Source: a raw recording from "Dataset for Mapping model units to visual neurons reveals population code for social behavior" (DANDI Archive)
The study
The authors ask how lobula columnar (LC) neuron types, which carry visual signals from the fruit fly's optic lobe to the central brain, together encode the sight of a female and guide male courtship. They combine silencing of LC types during courtship, a neural network model and calcium imaging.

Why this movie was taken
It is one of many recordings made to measure visual responses of five types (LC6, LC11, LC12, LC15, LC17). A head-fixed male, 4-7 days old, on an air-supported ball views moving spots or an animated female on a screen to its right. The tissue is an optic glomerulus, the massed axon terminals of one LC type, which the file does not name. GCaMP6f brightens with calcium. Left: fluorescence. Right: smoothed rise above each pixel's 25th percentile in this clip, black to white. Single two-photon plane; 59.7 s excerpt of a longer session, 200 frames about 0.3 s apart, each averaging 15 raw frames. Sideways motion was corrected; depth motion and bleaching were not. Speckle is photon noise. Stimulus identity and times, scale and orientation are not recorded. The excerpt was not chosen for its content and may be uneventful.

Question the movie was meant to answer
Does calcium in these terminals change during the visual session, and if so when and where?

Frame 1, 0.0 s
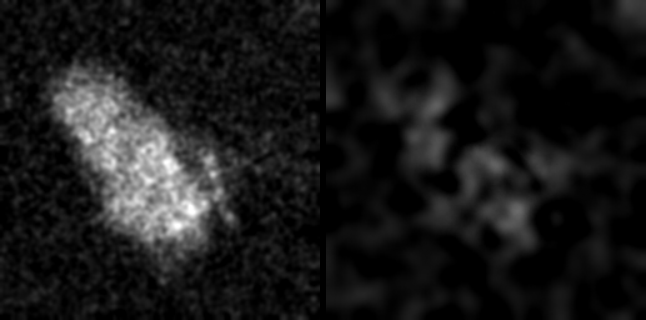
The axon terminals of one LC type, packed into an elongated optic glomerulus, are close to, but probably slightly above, their resting calcium level as the clip opens. From other work, each of the dozens or more cells in an LC type (65 for LC6, PMC7744102) reads a small patch of the visual field with dendrites in the lobula, then sends an axon to the shared glomerulus, where for most types no retinotopic order is detectable by light microscopy (PMC5293491). When a preferred feature, such as a small moving object, drives the dendrites, depolarisation opens voltage-gated calcium channels in the terminals. The calcium triggers transmitter release onto central neurons that can steer courtship, and GCaMP6f reports it. The experiment asks whether the sight of spots or a fictive female raises that calcium, and whether the whole population or only some axons take part.

For now the terminals glow throughout the neuropil, since GCaMP6f fluoresces somewhat even at rest. A thin, dim strand alongside one flank is probably a few separate neurites. The rise map shows weak patches inside the glomerulus, several times stronger than the residue over unlabelled tissue, so they are more than photon noise there. They could be the tail of earlier activity or the start of a new rise; a single frame cannot say which, and no strong response is under way yet.

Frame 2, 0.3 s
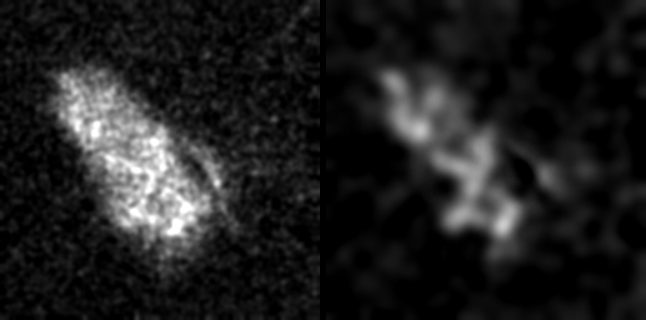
Calcium is probably rising in axon terminals along the whole glomerulus. Within about 0.3 s the mean fluorescence of its interior climbs by about 13%, and every stretch from the narrower to the broader end takes part, while the surrounding unlabelled tissue stays flat, so photon noise does not explain it. GCaMP6f can brighten this fast when spikes or graded depolarisation open calcium channels in terminals. The rise map picks out a branching chain of patches, which suggests that some axons or branches are driven more than their neighbours.

The outline of the glomerulus hardly changes, so a new section through it is a poor explanation for a gain shared by all of the interior. Terminal branches do look crisper in the raw fluorescence, and the flanking strand, ragged before, now appears as a thin, curved process separated from the neuropil by a dark gap, which supports the earlier reading of it as neurites. Slight refocusing may therefore sharpen the pattern. A real response should persist or decay smoothly over the next frames.

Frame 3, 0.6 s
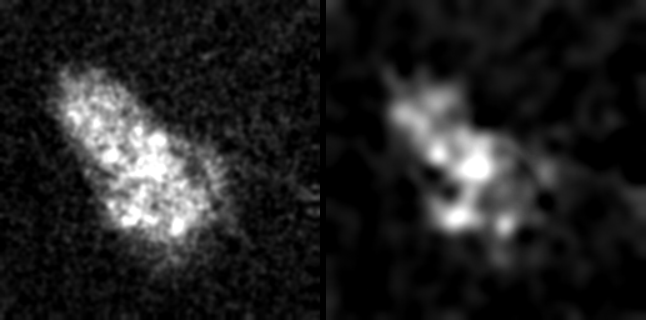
Calcium keeps climbing in terminals throughout the glomerulus, now about 28% above rest averaged over its interior. Nearly the whole interior is raised, most strongly in a cluster of terminals midway along and in smaller groups elsewhere. Varicosities, the swellings where axons hold their release sites, could produce such compact hot spots if calcium channels opened repeatedly in the more strongly driven axons and GCaMP6f signal summed over several hundred milliseconds. A shared rise with hot spots fits input reaching many axons of the type at once, with some driven harder than others.

The raw fluorescence has changed in texture from branching strands to rounded puncta, and the flanking neurite is ragged again, so a small refocusing may add to the patchwork. It would redistribute bright swellings rather than lift the mean of the entire interior while the outline stays the same. The rise has therefore met the test of persistence set at 0.3 s; any link to a visual stimulus remains untested.

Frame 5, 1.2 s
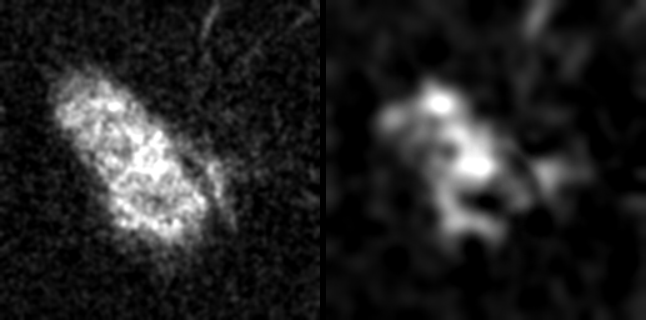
Calcium stays raised across the terminal population, holding a plateau 25 to 29% above rest through 0.9 and 1.2 s. Single GCaMP6f responses to a brief event usually decay within several hundred milliseconds, so a plateau this long needs continued calcium entry, as in axons still being driven. Within it the strongest sites turn over. Terminals at the narrower end lead at 0.9 s and then ease, the group midway along holds its place from 0.6 to 1.2 s, and the spots at the broader end fade into a weaker band. Different axons, or different branches of them, probably contribute most at different moments.

A separate thin process beyond the glomerulus, invisible at 0.3 s and faint at 0.6 s, brightens stepwise to 1.2 s along with the terminals. It may be a labelled neurite, perhaps an axon of the same type, filling with calcium at the same time, or it may have entered the focal plane. Focus shifts could also exchange some varicosities, but they do not explain a sustained rise of the whole interior under an unchanged outline.

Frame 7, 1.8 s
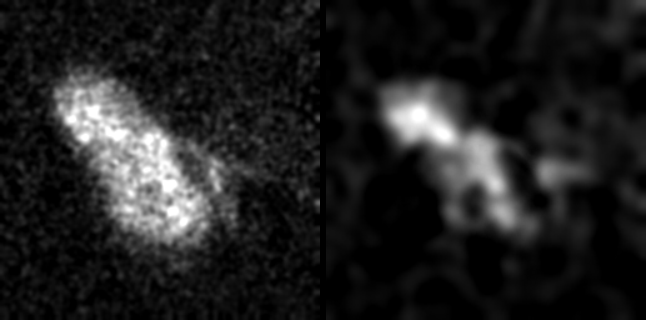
Calcium remains about 24% above rest across the glomerulus, while its strongest site moves from the terminals midway along to those at the narrower end. The middle group eases by 1.5 s, leaving a band along the flank facing the separate neurites. Then, within one frame, terminals at the narrower end brighten into a compact cluster, beside rather than on the spot that was bright at 1.2 s. One set of axons is probably losing its drive while others gain, on top of a calcium level that stays raised in all of them, as might happen if a stimulus crossed different receptive fields. With retinotopy largely lost here, though, that path could not be read from position.

The thin process beyond the glomerulus fades over the same interval, and the glomerulus gains a slight waist below the narrower end, so a small focus change may sharpen the move. It is too small to create the overall rise.

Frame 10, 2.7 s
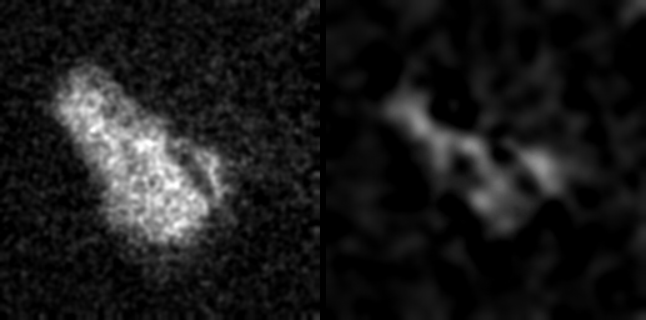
The terminals have now almost completed a calcium transient that began at 0.3 s and involved the whole glomerulus. The interior peaks a second time at 2.1 s, again about 29% above rest, with the narrower end up by about half; it is at 19% by 2.4 s and 10% by 2.7 s. Losing two thirds of the signal in 0.6 s fits the end of drive followed by channel closure, calcium extrusion and GCaMP6f unbinding, and LC-type terminals elsewhere give GCaMP6f responses lasting several hundred milliseconds (PMC9651947). A strip of terminals toward the broader end, on the flank facing the separate neurites, also peaks at 2.1 s and fades alongside. Two distant groups peaking together suggests shared input, or one stimulus driving many axons.

As the terminals dim and lose their bright puncta, the flanking neurite sharpens, so focus may have moved a little too. A smooth fall shared by every stretch of the interior still favours calcium strongly. No stimulus can be tied to it.

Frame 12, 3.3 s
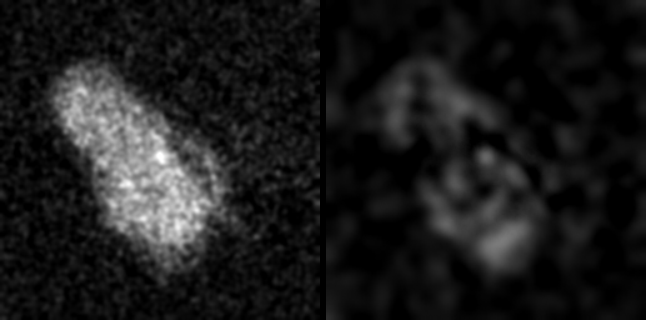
The terminals are finishing their calcium decay as a different depth of the glomerulus comes into view. The interior has fallen to about 6 to 8% above rest, and no new response begins here. By 3.0 s the chain of raised terminals and the flanking neurite's signal have given way to a weak, diffuse rise with one stronger patch midway, and by 3.3 s that too has broken up. The rise now traces the rim of the narrower end and fills the tip of the broader end, where labelled neuropil reaches farther than at 2.7 s. Calcium entering terminals should brighten them in place, whereas a section through a longer part of the glomerulus would add signal at its edges, as seen. The neurite, now faint and less clearly separated from the neuropil, agrees.

This motion therefore begins after most of the transient has already decayed, and differs from it in kind: the earlier rise lifted the interior under a steady outline, while this one changes the outline as the interior dims. Some axons at the broader tip could still be weakly active.

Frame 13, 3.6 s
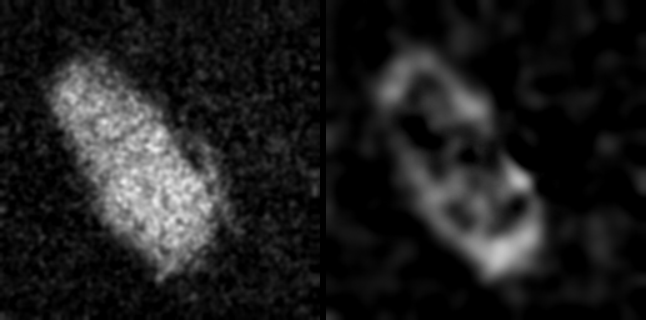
The brain has probably moved farther in depth, so that the plane now cuts a wider section of the glomerulus, with no clear new calcium response in its terminals. The rim of rise at 3.3 s has strengthened into an almost complete outline, brightest at the tip of the broader end and on a shoulder facing the separate neurites, while the core stays weak and parts of it sit near baseline. In the raw fluorescence, labelled neuropil reaches a sharper tip there. A sideways slip would brighten one edge and dim the opposite one, and driven axons would have little reason to occupy only the whole perimeter. This strengthens the depth reading from 3.3 s.

Such movement could come from the fly walking or from muscle contractions in the head, neither visible here. Activity in axons at the broader tip remains possible, but the dim core argues against a strong response across the whole population.

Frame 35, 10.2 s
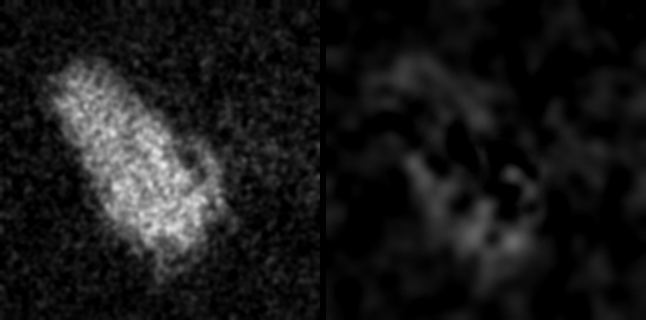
The brain probably stayed displaced in depth for more than five seconds, then moved back, and the terminals show no clear calcium response across this interval. The rim of rise outlasts 3.6 s. It breaks up somewhat at 4.8 s, when terminals across the broader end also look weakly raised, then recurs at each later view through 9.0 s, strongest at the broader tip and with much of the middle near baseline. By 10.2 s most of it is gone. The neuropil looks narrower and its broader tip fainter, while the flanking neurite again stands apart across a dark gap, as it did early in the clip. Signal and anatomy changing together within about 1.2 s point to a new section through the glomerulus rather than axons clearing calcium.

This supports the depth reading from 3.6 s. Sustained drive to axons near the edge could also hold a rim up, but would not explain the altered outline. Small responses could be hidden beneath this motion.

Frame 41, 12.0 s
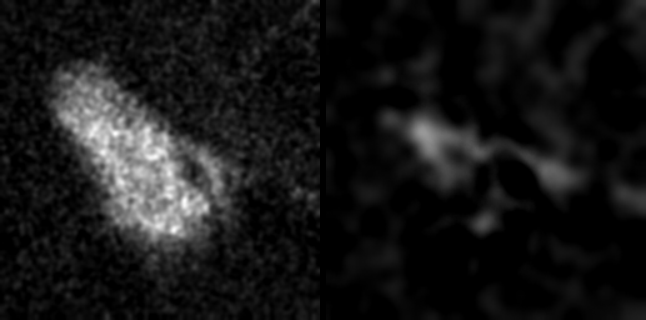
The brain probably finished its shift in depth by about 11 s, bringing the flanking neurite into focus, and at 12.0 s a group of terminals begins to brighten, probably by calcium entry. From 10.8 s a band of rise follows the glomerulus's near flank and continues onto the outer side of the neurite, where it persists through 12.0 s. Over the same interval the neurite sharpens into a curved process, the gap beside it darkens, and the broader tip loses most of its faint extension. Such matched anatomical changes favour a new section over firing in that neurite, so the return I described at 10.2 s was not complete by then.

At 12.0 s terminals in the narrower half, away from the neurite, brighten within one frame into a compact cluster, that stretch of neuropil standing nearly a fifth above rest. A few driven axons could do this, and GCaMP6f is fast enough. The outline hardly changes in the same frame, so calcium is the better reading, although varicosities entering focus remain possible. A smooth decay in place would favour calcium.

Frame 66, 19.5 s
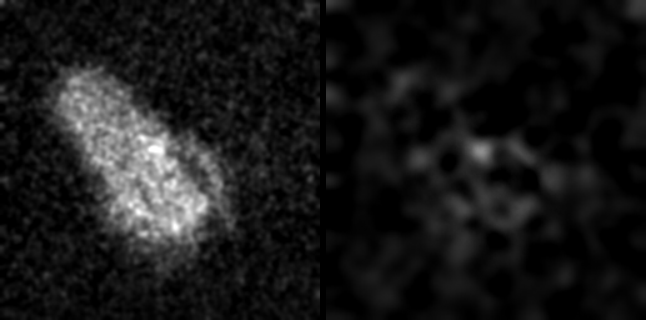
The terminals give a brief calcium transient shared along the whole glomerulus, then stay near rest for the remainder of these 7.5 s. The cluster that brightened in the narrower half at 12.0 s spreads: by 12.3 s every stretch of the interior is raised, about 16% on average, and the pattern has the same chain of patches as the opening response. It falls to 12% at 12.6 s and 5% at 12.9 s and is gone by about 13.5 s. The outline and the dark gap beside the flanking neurite stay the same, so a smooth rise and fall in place, the test I set, favours calcium over focus. A thin process beyond the glomerulus also brightens at 12.3 and 12.6 s, as it did during the opening response, which hints that it shares the drive. About a second is the course expected of a short burst of input to many axons.

Afterwards the plane stays close to one depth. The neurite's rise holds until 17.1 s, then weakens as the process becomes fainter, so focus explains its signal better than firing. One small group of terminals, on the flank facing the neurite, flickers in one place, including a compact bright punctum at 19.5 s. Repeated drive to a few axons could do this, but a large varicosity drifting slightly through focus would look similar.

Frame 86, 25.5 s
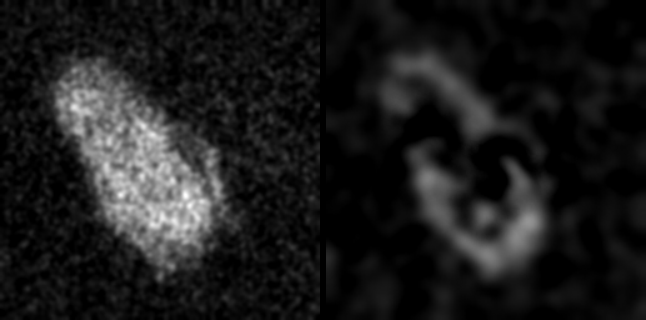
The terminals probably had a weak calcium rise lasting about 1.5 s before the brain moved in depth again. At 22.5 s a diffuse rise fills the neuropil of the narrower end and extends weakly into the broader half, lifting the interior by about 8%. It stays raised over four more frames, is strongest midway along by 23.4 s, and has mostly faded by 24.0 to 24.6 s. Because it fills the interior while the outline and flanking neurite change little, modest calcium entry into many axons is the better reading, though it is weaker than the transients at 0.3 and 12.3 s and a small focus contribution remains possible.

By 25.5 s the rim of rise has returned, with a darker core, and labelled neuropil reaches a longer broader tip. This repeats the pattern of 3.6 to 9.0 s, so the brain has probably returned to a similar displaced depth, as recurrent body or head movement could cause; the steady depth of the preceding seconds was temporary. The interior's mean fluorescence stays close to rest during this change.

The bright punctum of 19.5 s is gone by 20.4 s, which gives no support to sustained drive of those axons. The neurite's patch at 21.6 s accompanies a change in its shape, so focus probably explains it.

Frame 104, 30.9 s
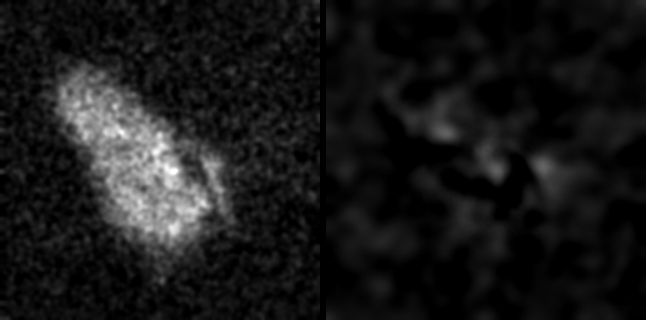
The brain probably held its displaced depth for about five seconds and then returned within about 0.9 s, with no clear calcium response in the terminals. The rise along the rim strengthens by 26.4 s, persists with varying strength through 30.0 s, and is almost gone by 30.9 s. GCaMP6f could dim that fast, but the anatomy changes with it: the broader end loses its blunt tip to a faint wisp, the glomerulus narrows, and the dark gap beside the flanking neurite reopens. The mean fluorescence of the interior is the same before and after, as expected if only the section changed. The compact bright spot on that flank lies where the gap had closed, so neuropil entering the section explains it better than strongly driven axons.

With the earlier episode, this suggests that the brain alternates between two fairly repeatable positions. In other head-fixed flies, muscle contractions move the head enough that the proboscis is glued down (PMC8846588), and something similar may act here. Terminals inside the broader half are weakly raised at times, most broadly at 30.0 s, so modest activity in a few axons remains possible. The faint patches left midway at 30.9 s are too weak to interpret.

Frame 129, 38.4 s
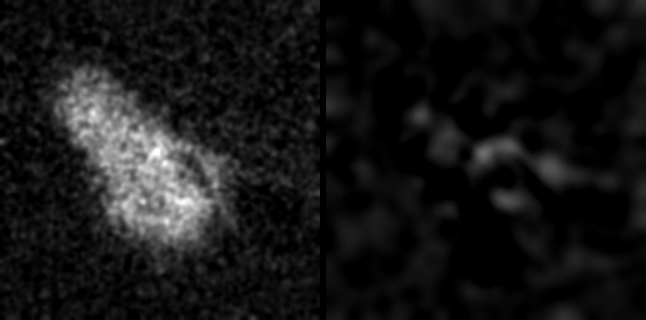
The axon terminals probably give one very brief calcium rise at 33.0 s and otherwise stay near rest for these 7.5 s, while the brain remains near the position it returned to at 30.9 s. At 33.0 s a broad, diffuse rise fills the interior of both halves, about 11% above rest, from about 3% one frame earlier; it is back to about 3% by 33.3 s, with a faint trace at 33.9 s. The outline and the dark gap beside the flanking neurite do not change with it, so a short volley reaching many axons explains it better than a new section. Because the peak is one frame long, this is less secure than the transient at 12.3 s.

The flanking neurite stands apart across its dark gap throughout and carries a rise at every view, which fits a process held in focus better than several seconds of firing. Terminals along the neurite-facing side of the narrower half form a band of rise at 34.8 s that thins by 36.0 s and breaks up by 37.2 s. Brief drive to a few axons could produce this, but a similar band accompanied the focus change at 10.8 to 12.0 s. At 36.0 and 38.4 s the glomerulus also looks slightly more waisted and its faint broader tip recedes, so the plane still wavers. The arc of raised terminals midway along that flank at 38.4 s appears with this change, so varicosities entering focus are at least as likely as new calcium entry.

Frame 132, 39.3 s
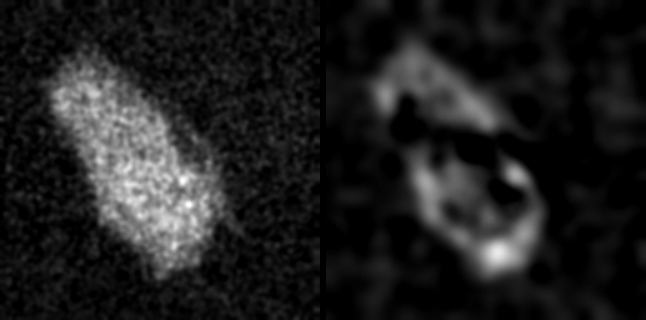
The brain has probably shifted again to its displaced depth, its third such move in the clip, and the terminals give no clear sign of a calcium response. The move takes about 0.6 s: at 38.7 s the section is little changed, by 39.0 s the broader end lengthens while the flanking neurite still stands apart, and by 39.3 s neuropil reaches a pointed broader tip and the neurite's dark gap has largely closed. The rise follows that new outline, strongest at the tip, with a compact spot where the gap closed, much as in the earlier episodes. Axons driven by a visual feature should brighten without lengthening the glomerulus.

The displaced position therefore does look repeatable; the wavering I noted at 38.4 s may apply mainly to the other one. The arc of raised terminals midway along shrinks at 38.7 s and is mostly lost by 39.0 s, too briefly to separate calcium clearance from focus. Weak activity within the narrower end, where the rise extends inward from the rim, remains possible.

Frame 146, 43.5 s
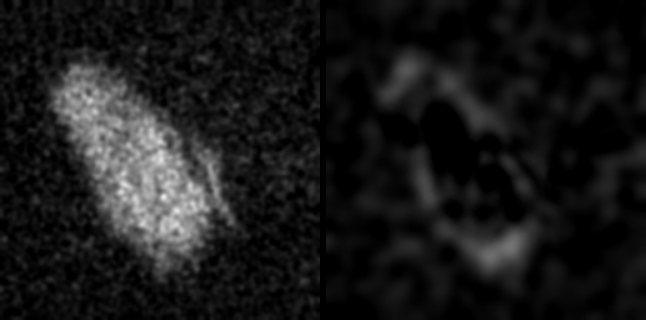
The brain probably held its displaced depth for about four seconds and then moved about halfway back, with no clear calcium response in the terminals. The rim of rise persists from 39.3 through 42.9 s, while a band of terminals across the middle of the glomerulus stays near baseline, which argues against drive to the whole population. By 43.5 s the rim has dropped sharply, the glomerulus looks slimmer and the flanking neurite is a crisp process. Weak signal left at both ends, and a faint broader tip, suggest that the return is incomplete. The interior's mean fluorescence does not change as the rim fades, so no calcium needs to have been cleared.

The neurite separated briefly at about 42.0 s, while the rim was still strong, and was less distinct again by 42.3 s. The tissue may therefore drift or tilt before the main return, which takes several frames, as it did before 30.9 s. Patches inside the broader half change shape from view to view, too unsteady to distinguish modest activity in a few axons from noise or focus.

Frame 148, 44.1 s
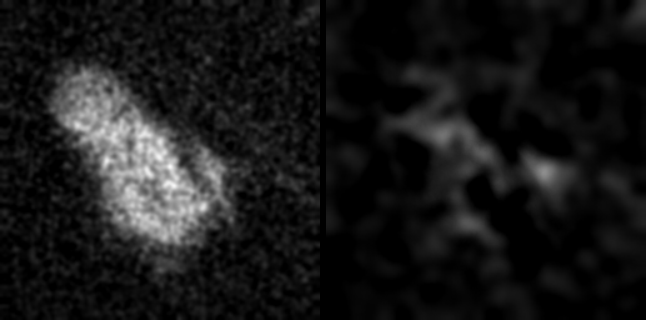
The brain probably finished leaving its displaced depth and carried on to another section of the glomerulus, so new calcium entry into the terminals remains unproven. The rim of rise left at 43.5 s is gone by 43.8 s, which supports the incomplete return I inferred then. By 44.1 s the glomerulus has a waist below a rounded, dimmer narrower end, and the broader tip is reduced to a faint, almost separate wisp, much like the wavering sections at 36.0 and 38.4 s.

The flanking neurite widens from a crisp process into a thicker, looser group beside the dark gap, where a spot of rise grows over both frames. More neurites or swellings entering focus explain this better than firing in one process.

Terminals near the waist form a stronger branching band at 44.1 s, with brighter puncta in the raw fluorescence. Brief drive to a few axons could produce it, but it follows the new outline and has not yet persisted.

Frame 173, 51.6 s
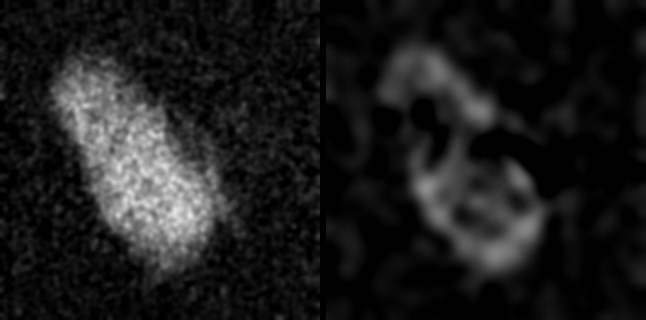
The brain has probably moved to its displaced depth for a fourth time, after several seconds in which the terminals showed one weak calcium rise. The branching band of 44.1 s is largely gone by 45.3 s, together with the waist, so it gives no support to lasting drive. At 47.7 s a faint, patchy rise appears in terminals of both halves, peaks by 48.0 s at about 6% above rest, and falls to 2 or 3% within another 0.6 s. By 49.2 s the rise map has contracted to a wedge of terminals facing the flanking neurite, and by 50.4 s only thin traces remain. Modest calcium entry into some axons probably did this, as at 22.5 s, because the outline stays unchanged while the interior brightens; at this size some contribution from focus cannot be excluded.

By 51.6 s the neurite has blurred and its gap has nearly closed, while the rise forms a rim around the broader half and an arc over the narrower end, with part of the middle near baseline. This familiar pattern favours movement. The displaced episodes begin at uneven intervals, consistent with occasional body or head movement, though neither is visible.

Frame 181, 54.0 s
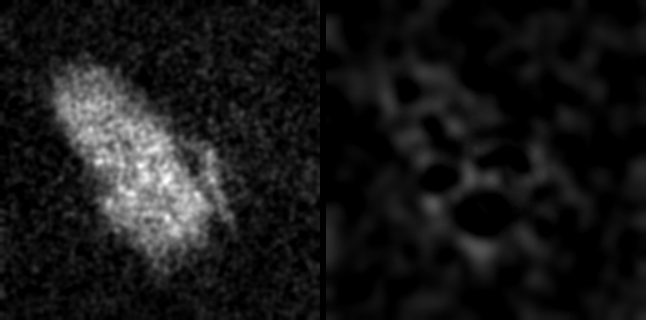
The brain probably held its displaced depth for about two more seconds and then made most of its return within roughly 0.3 s, while the terminals gave no clear calcium response. The rim of rise persists through 53.7 s, with a band of terminals across the middle near baseline. By 54.0 s nearly all of it is gone, as the glomerulus slims, its broader tip fades and the flanking neurite stands crisp beside a reopened gap. GCaMP6f usually needs longer than one such frame to lose nearly all its signal, and axons clearing calcium would not change the outline, so timing and anatomy both favour movement.

At 52.5 s the rim weakens and the neurite briefly separates, then both changes reverse, so the brain probably started back and slipped out again. The final return is quicker than those before 30.9 and 43.8 s, which took about 0.9 s; a muscle contracting or relaxing could move tissue this fast. A small patch inside the broader half comes and goes, too weak and unsteady to identify driven axons.

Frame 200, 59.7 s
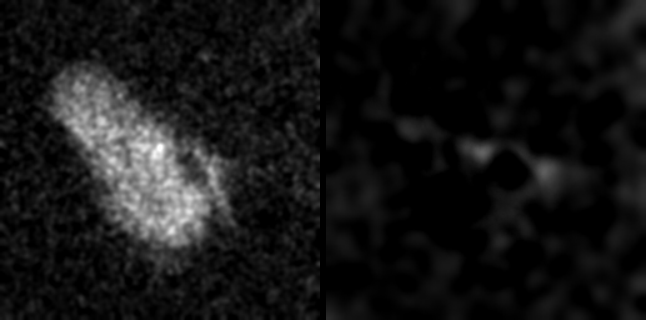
The axon terminals stay near resting calcium to the end of the clip, while the brain keeps roughly the position it regained at 54.0 s. Faint patches at 57.0 and 57.9 s, along the neurite-facing flank and then in the narrower end, do not hold their places, so they give little support to sustained drive, and the interior as a whole stays within its resting scatter.

At 58.8 s a stronger arc of rise runs from terminals midway along that flank, around the dark gap and into the flanking neurite. By 59.7 s it has weakened to a spot at each end. An axon firing into its terminals could do this, but a faint arch joins the neurite to the neuropil throughout this interval, so a standing link moving further into focus is at least as likely. The processes I called separate therefore probably join the glomerulus, perhaps as axons entering it.

Across the excerpt, depth motion explains the largest changes in outline and the rims of rise. It does not explain the transients at 0.3 to 2.7 s and about 12.3 s, which raised calcium along the whole glomerulus under a steady outline, nor probably the weaker rises at 22.5, 33.0 and 47.7 s. Whether any of them was visual cannot be told without stimulus times.

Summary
Each cell of an LC type reads a patch of visual space in the lobula and sends an axon to a shared glomerulus. Depolarised terminals there admit calcium, which triggers transmitter release onto central neurons and brightens GCaMP6f. Here the terminals rested for most of the minute, interrupted by a few transients shared along the whole glomerulus.

The largest began at 0.3 s, held 23-29% above rest from 0.6 to 2.1 s while its hottest sites moved, and then fell with a time constant of about half a second. A second, about 16%, peaked at 12.3 s and was gone by about 13.5 s. Weaker rises followed at 22.5-23.7 s (up to 8%), 33.0 s (11%, one frame at peak) and 47.7-48.0 s (6%). In all of these the interior brightened while the outline stayed almost the same.

A different kind of change probably came from the brain moving in depth. In four episodes (about 3.6-9.9, 25.5-30.3, 39.3-43.5 and 51.6-53.7 s) the glomerulus widened by about a fifth, its broader tip lengthened, the gap beside the flanking neurites narrowed, and the rise traced the rim, while the mean fluorescence of the interior hardly changed.

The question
Yes: calcium in these terminals very probably changes, clearly at 0.3-2.7 s and about 12.3 s, and probably at 22.5, 33.0 and 47.7 s. The rise reaches every stretch of the glomerulus but is uneven, strongest midway along and then at the narrower end in the first event, so many axons take part and some are driven harder. The rims of rise are motion, not calcium: they change the outline and leave the interior's mean alone, and the end at 54.0 s is too abrupt. That same steadiness is why motion is a poor explanation for the interior transients, though with one plane and one colour a small contribution to the weakest three cannot be excluded. Without stimulus times, none can be called visual, and the LC type is unknown.

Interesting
1. The brain returned repeatedly to a similar displaced depth for about 2-6 s. Proboscis, gut or neck muscles, or bouts of walking, could pull it. I am fairly confident of the movement, not of its cause. Film the fly and ball while imaging volumes with a calcium-insensitive red marker. Walking would matter in its own right, since it weakens responses of several small-object LC types, including LC11, LC12 and LC15, but not detectably LC6 or LC17 (PMC9651947).

2. A thin process beyond the glomerulus, near invisible at rest, brightened at 0.9-1.5, 12.3-12.6 and 22.8 s, each time with the terminals. It may be an axon of the same type sharing the drive, or another neurite that a small movement brings into focus; confidence in shared activity is moderate. Use sparse labelling and volume imaging to follow it into, or past, the glomerulus.

3. The flanking neurites join the neuropil through a faint arch around a dark gap, visible when quiet frames are combined. They are probably LC axons entering the glomerulus, but could be off-target labelled cells; the gap could hold glia, trachea or unlabelled neurites. I am fairly sure of the link in this plane, unsure of their identity. Trace them in a z-stack with a glial marker, or in the connectome.

